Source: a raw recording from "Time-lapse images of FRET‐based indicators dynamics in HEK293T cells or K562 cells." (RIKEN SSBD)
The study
The authors test FRET-based indicators of binding between clustered protocadherins, adhesion proteins involved in neuronal self-recognition, on neighbouring cells. Original and optimized linkers, and matched and mismatched protocadherin pairs, are compared.

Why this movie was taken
It is one of several close-ups of a single donor-acceptor contact, here a mismatched pair with optimized linkers. Two populations of live human HEK293T cells were co-cultured and imaged 24 h later: one expresses a mouse γB2 chimera (EC2-EC3 from γA3) with mTurquoise2 in EC1, the other γB2 with Venus in EC5; both lack the intracellular domain. Top, cyan: donor (405 nm excitation). Bottom, yellow: acceptor excited directly at 515 nm, not a FRET channel. Same 27.6 x 7.2 µm field, one confocal plane, 60 frames about 1.04 s apart (0 to 61.1 s). Between frames 10 (9.3 s) and 11 (10.5 s), a 515 nm pulse was aimed at an undrawn 2.8 µm circle, about 46% from the left and 42% from the top of each panel, to bleach Venus. In this assay, donor brightening there would indicate FRET. Lightly smoothed and enlarged 3x; fixed contrast per channel; no drift or fading correction; brightest acceptor pixels saturate.

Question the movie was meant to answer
Does donor signal in the targeted spot change after the pulse, compared with the rest of the contact, and how does acceptor signal behave over time?

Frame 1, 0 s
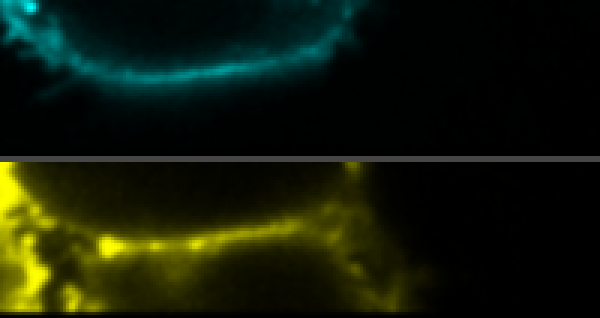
Clustered protocadherins normally identify matching cells by binding between membranes. Known structures show EC1-EC4 of two molecules lining up antiparallel, with EC2 facing EC3, so one partner's EC1 lies near the membrane-proximal end of the other. A bound pair should therefore bring mTurquoise2 in EC1 close to Venus in EC5, allowing FRET that quenches the donor. Here the γA3 EC2-EC3 should fit γB2 poorly, so little trans binding is expected. Bleaching Venus tests this, because any quenched donor would brighten.

Before the pulse, the two cells already lie against each other. The donor cell carries its chimera mainly at the surface, as a thin mTurquoise2 rim around a dim interior, and Venus-γB2 follows the same arc. This overlap shows membranes apposed within optical resolution (hundreds of nanometres), whereas FRET needs under about 10 nm, so it does not show binding. Venus is uneven: a few bright puncta, possibly clusters, membrane folds or vesicles, dot one half of the contact, and very bright, ruffled Venus-rich membrane lies beyond that end. The donor rim has no obvious matching puncta, which argues against strong co-recruitment there. The pulse will hit a smoother stretch toward the other end.

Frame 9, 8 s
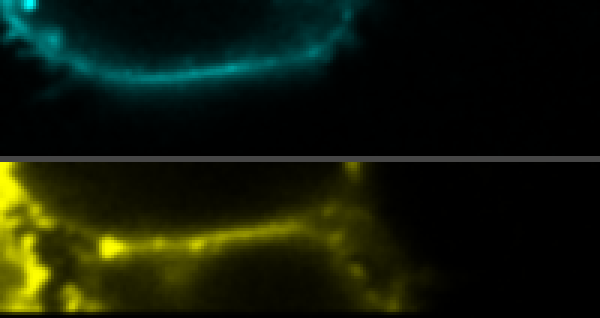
The contact holds its course over these eight seconds, giving a usable baseline for the pulse. The donor cell's mTurquoise2 rim in the smooth stretch to be targeted stays within a few percent. Venus-γB2 there dims gradually, by about 8%, and the rest of the line dims alongside it, probably because the imaging light itself bleaches Venus. A later sudden change confined to that stretch would therefore be hard to blame on this fading, or on the cells pulling apart or sliding. A steady pattern does not mean the molecules are still, because unbound protocadherins can diffuse within the membrane without altering the average signal.

The Venus-rich structures differ in persistence. The largest punctum keeps its place and wedge-like shape, as a membrane fold or stable cluster would, while the small one next to it weakens within a few seconds and is partly visible again by 8 s. That flicker probably reflects a small vesicle or membrane ruffle shifting through the focal plane, rather than protocadherin assembly and disassembly. The donor rim shows no matching flicker there, so nothing links it to trans binding.

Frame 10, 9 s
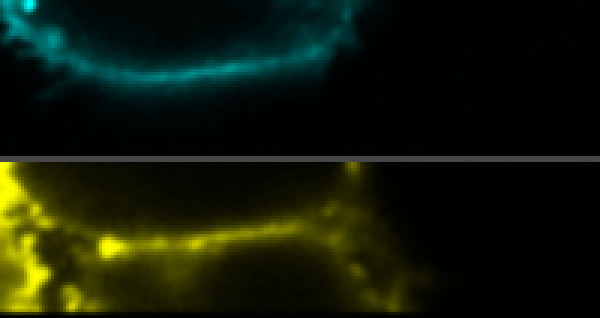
The contact does not visibly change in this last frame before the pulse. Along the targeted stretch, the mTurquoise2 rim and the Venus-γB2 line keep their course, and their brightness differs only by the usual frame-to-frame flicker. The large Venus wedge and the small punctum beside it also stay in place.

Venus is still intact here, so if any donor is being quenched, it is already dimmed in this frame. Unquenching takes nanoseconds once Venus is destroyed, so a FRET signal should appear as a donor step in the very next frame, limited to the spot and larger than this flicker. If the mismatched γA3 EC2-EC3 prevents trans binding, as expected, Venus should drop with no such donor step. A slow donor drift, or one shared along the whole rim, would more likely reflect membrane movement or focus.

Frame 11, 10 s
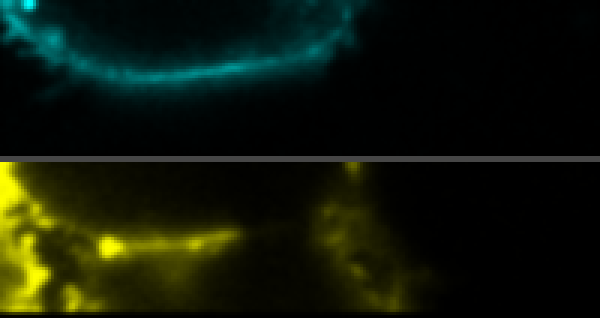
The pulse has destroyed Venus fluorescence along the targeted stretch, yet the donor does not respond as a bound, FRET-active pair should. The Venus-γB2 line falls almost to background over roughly 3 µm, while the large wedge, the punctum nearer the spot and the Venus membrane beyond its far side persist. This is photobleaching rather than the neighbour withdrawing its membrane: the loss is abrupt and confined to the spot, and the mTurquoise2 rim stays continuous on the same course.

Across from the dark gap, the donor rim shows no brightening beyond its usual flicker. Little mTurquoise2 was therefore being measurably quenched by Venus, as expected if the γA3 EC2-EC3 fits γB2 poorly. A small bound fraction could still hide within the noise.

The gap's fairly sharp edges show that unbleached Venus-γB2 has not substantially refilled it within about a second. Diffusion from the flanks could do so later, so recovery alone would not indicate binding.

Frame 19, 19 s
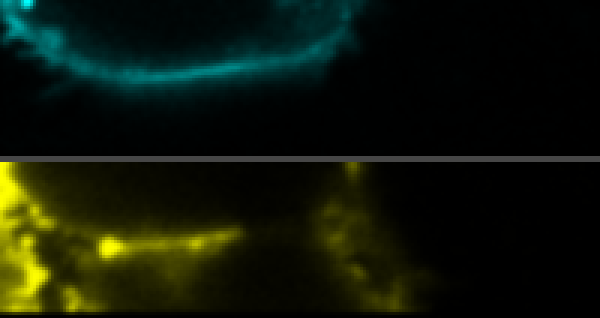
Venus-γB2 hardly refills the bleached stretch: nine seconds after the pulse, the acceptor line still stops at the near edge of the gap. That edge has neither moved into the gap nor softened appreciably, and only a faint trace, about a tenth of the former signal, follows the old membrane course. The trace rose slightly in the first second or two and then levelled off. That would fit a little Venus recovering from a reversible dark state, or a small fast-moving fraction, rather than a front of unbleached molecules spreading in. The intact line dims a little along its length, as continued imaging bleaching would cause.

Lack of refilling does not by itself indicate trans binding. These proteins lack the intracellular domain, so cytoplasmic anchoring through it is ruled out, but cis-association or crowding could slow them. The pulse also probably bleached membrane above and below the focal plane, so replacements must travel micrometres from the sides.

The mTurquoise2 rim opposite the gap shows no delayed rise and remains even with its flanks. With Venus still largely absent there, this strengthens the case against much FRET in this mismatched pair. The persisting wedge and puncta show that the contact itself remains intact.

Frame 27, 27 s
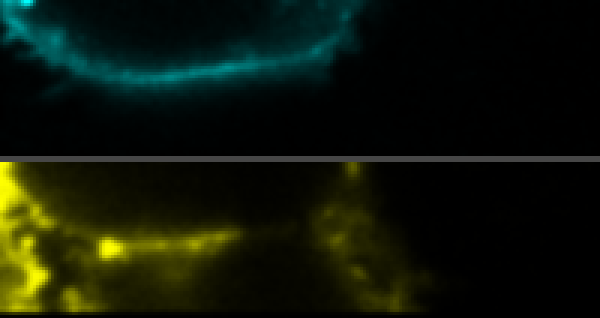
Venus-γB2 is still not measurably crossing the edge of the bleached stretch. About 17 s after the pulse, the intact line ends at nearly the same place and only a faint trace follows the old membrane course across the gap. The trace has become slightly brighter in the half away from the intact line, so any return is small and local rather than a spreading front. A freely mobile adhesion protein would behave differently: LI-cadherin diffuses at about 0.12 µm²/s within contacts of the related HEK293 cell (PMC3478510) and would spread about 2 µm in this time, enough to blur the edge and fill much of the gap. Most Venus-γB2 here is therefore probably hindered, perhaps by cis-association or crowding. Ongoing bleaching by the imaging light hides part of any return, since the line beside the gap is also dimming.

The mTurquoise2 rim opposite the gap does not rise; it fades a few percent, as its flank does. About a micrometre beyond the bleached stretch, the donor cell is beginning to show a faint protrusion at the end of the contact, too weak as yet to interpret. Donor and acceptor thus give separate answers: restricted Venus-γB2 movement, but no detectable unquenching.

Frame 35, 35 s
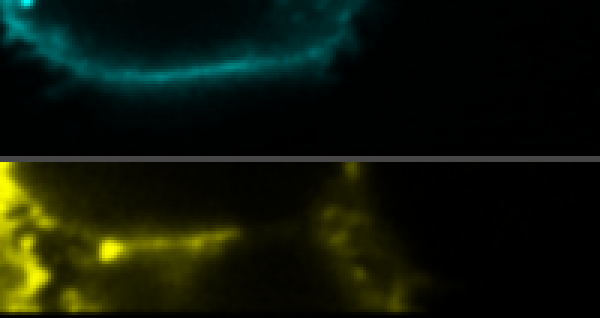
Venus-γB2 still barely exchanges between the bleached stretch and its flank. About 25 s after the pulse, the bright acceptor line ends at the same place. The edge is only marginally softer than just after the pulse, when optical blur already spread it over about 1 µm, so most molecules beside it have probably diffused at well under 0.01 µm²/s. This strengthens the case for a hindered pool, perhaps held by cis-association or crowding, because gradual fading could dim returning Venus but would not keep the boundary this sharp. The faint trace has strengthened slightly, but only in the half away from the intact line, which could be a small delivered vesicle or membrane from outside the plane. The large Venus wedge persists but shifts about 0.1 µm away from the donor cell, as a fold or vesicle might when its membrane flexes.

The donor cell now shows a thin mTurquoise2-bearing process, about 1 µm long, at the end of the contact just beyond the bleached stretch. It is probably a filopodium or membrane fold growing or moving into the plane. The rim opposite the gap stays continuous, with no sustained local rise, so the movie continues to show no detectable unquenching, as expected for a mismatched pair.

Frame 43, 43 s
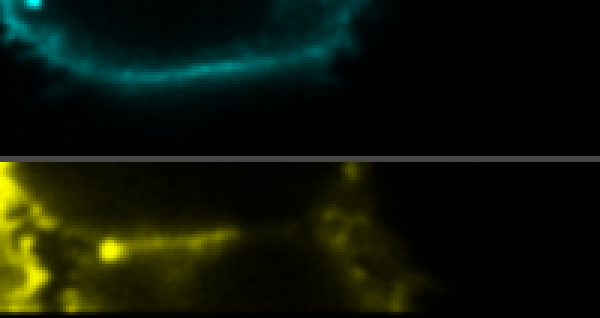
Venus-γB2 remains largely trapped where it was. Some 33 s after the pulse, the intact line still ends at the same edge, and a faint trace crosses the gap, a little stronger in one patch in the half away from the line. The line has lost about a fifth of its brightness since the pulse, equally beside the gap and farther away, which points to gradual bleaching by the imaging light more than loss of molecules into the bleached stretch. Comparing Venus-γB2 membrane touching no donor cell would help show whether contact itself slows the protein.

The large Venus wedge looks rounder while staying in place. Part of this is imaging: its taper fades at the same rate as the rest of the line while its core stays saturated. A modest rounding may remain, as if a fold or vesicle turned or shifted in focus, but compaction is not shown.

The donor cell's thin process at the end of the contact has strengthened further, so its membrane there is moving even though the contact beside it is stable. The mTurquoise2 rim opposite the gap still shows no local rise, so there is again no sign of unquenching in this mismatched pair.

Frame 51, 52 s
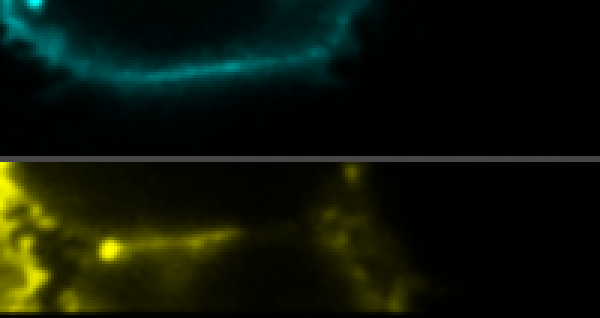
Venus-γB2 shows no net recovery over these nine seconds. About 42 s after the pulse, the intact line still stops at the same edge, and the trace across the gap is no stronger than nine seconds ago. The trace does hold level while the intact line keeps fading, so a trickle of unbleached Venus may be replacing what the imaging light destroys. It stays near a tenth of the former signal and is strongest in one small patch, not next to the intact line, so it is not a front of molecules diffusing in from there. Most Venus-γB2 beside the gap is therefore effectively immobile on this timescale. Cis-assembly, crowding or a local membrane barrier could each cause this, and the movie cannot separate them.

The large Venus structure stays compact at the same place, so its earlier change of shape was not the start of dispersal or departure. The donor cell's thin process at the end of the contact persists without further strengthening.

Opposite the gap, the mTurquoise2 rim varies only within its flicker and slow fading. With so little Venus returning, renewed quenching cannot explain the missing donor rise, which supports little trans FRET in this mismatched pair.

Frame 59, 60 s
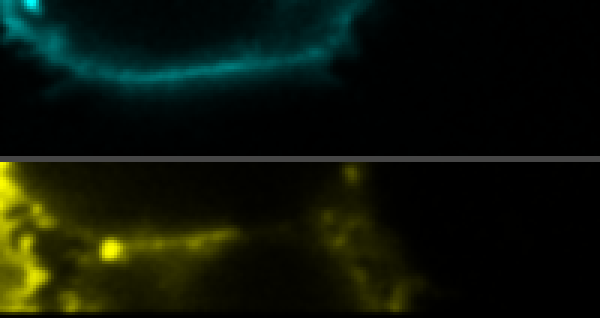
Venus-γB2 ends the recording with very little exchange across the bleach boundary. About 50 s after the pulse, the bright line stops at the same edge. The trace beyond it remains near a tenth of the former signal, apart from a faint patch reaching about 15% in the half away from the line. The remaining line is now about a quarter dimmer than just after the pulse, evenly along its length, more like imaging bleaching than protein moving into the gap. The compact punctum stays in place, so the contact remains intact.

The mTurquoise2 rim opposite the gap has not risen either. It is about a tenth dimmer than at the start, much like its flanks, which fits slow imaging bleaching. mTurquoise2 absorbs little at 515 nm, so donor bleaching by the pulse is unlikely to have cancelled a large unquenching step.

The movie therefore shows lasting acceptor loss without detectable FRET, as expected for a mismatched γA3 EC2-EC3 and γB2. Two matched γB2 contacts filmed the same way brighten at once by about 26% and 32%, so binding on that scale would have been seen here. Excess unpaired donor could still hide a few bound pairs.

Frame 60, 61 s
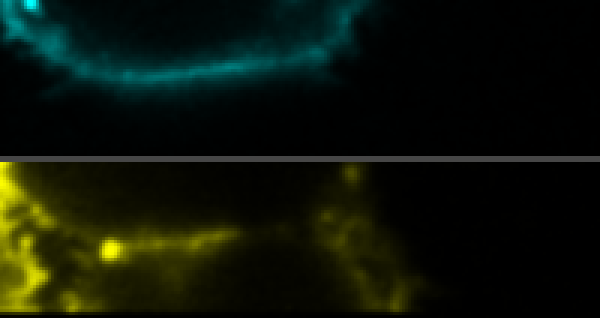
The contact does not visibly change in this final second, so the outcome stands: Venus-γB2 is still missing from most of the bleached stretch about 51 s after the pulse, and the mTurquoise2 rim opposite shows no rise beyond its flicker. The intact Venus line ends at the same edge, and the compact punctum stays in place. In the ruffled Venus-rich membrane beyond that punctum, slight changes in brightness are no larger than ordinary flicker.

Together, the two markers suggest that Venus-γB2 can be held in place without detectable trans FRET to its mismatched partner. Two matched γB2 contacts that do show a large donor step also fail to refill over the same time, so poor refilling does not track detectable trans binding. Cis-assembly, crowding or a local barrier could hold the protein, and bound pairs too few or too poorly oriented to transfer energy cannot be excluded. One contact cannot separate these possibilities.

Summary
Clustered protocadherins bind antiparallel across two membranes, so a bound pair would bring mTurquoise2 in EC1 near Venus in EC5, quenching the donor. Here the donor carries γA3 EC2-EC3, which should pair poorly with γB2. From 0 to 9 s the donor cell's rim and the neighbour's Venus-γB2 line followed the same stable course, showing apposition but not binding, while Venus faded about 8%. By 10 s the pulse had removed about 90% of the Venus signal along roughly 3 µm, while the donor rim stayed continuous with no step beyond its scatter. Venus scarcely returned: through 61 s the remaining line ended at nearly the same edge, and the faint trace across the gap stayed near a tenth of its former level, with one patch reaching about 15%. The line dimmed evenly by about a quarter after the pulse, probably largely from imaging bleaching, and the donor rim by about a tenth over the whole recording. From about 20 to 43 s the donor cell also showed a thin process at the end of the contact. The contact stayed intact, with poorly exchanging Venus-γB2 and no detectable unquenching.

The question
Largely answered for this contact. Donor signal in the targeted spot changes by less than about 1% across the pulse, or about 2% relative to the neighbouring rim, within the scatter; no delayed rise follows. Two matched γB2 contacts filmed the same way jump by about 26% and 32%, so binding on that scale would have been seen. Two other contacts of this mismatched pair change by about 1% and 5%, so small steps may occur in some. Acceptor behaviour is clear: abrupt local loss at 10 s, very little recovery through 61 s, and steady fading elsewhere. This fits little trans FRET in a mismatched pair. It does not prove an absence of binding, because excess unpaired donor or unfavourable fluorophore geometry could hide a small effect. More contacts are needed to put a limit on it.

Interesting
1. Venus-γB2 hardly crosses the bleach edge in 51 s, although it lacks its intracellular domain; LI-cadherin in HEK293 contacts, at about 0.12 µm²/s (PMC3478510), would have blurred it. Two matched contacts do not refill either, so the hold does not track detectable FRET. Cis-assembly, crowding or a membrane barrier could cause it; so could weak trans contacts without FRET. Poor exchange is fairly certain, its cause is not. Repeat the bleach on contact-free membrane and with cis-interface mutants.

2. The large Venus wedge shifts about 0.1 µm away from the donor cell at 30 to 35 s and then looks rounder. Much of the rounding comes from its taper fading beside a saturated core; a modest real change may remain. A fold or vesicle turning is possible, and internalisation is only a guess. Smaller puncta flicker or lose contrast without vanishing. Unsaturated z-stacks with a membrane dye and an endocytic marker would test this.

3. The donor cell's process, about 1 µm long, strengthens just beyond the bleached stretch from about 20 s and levels off by 43 s. It could be a growing filopodium or a fold moving into focus, and any link to the pulse is unproven. Fast volumetric imaging with and without a pulse would distinguish these.

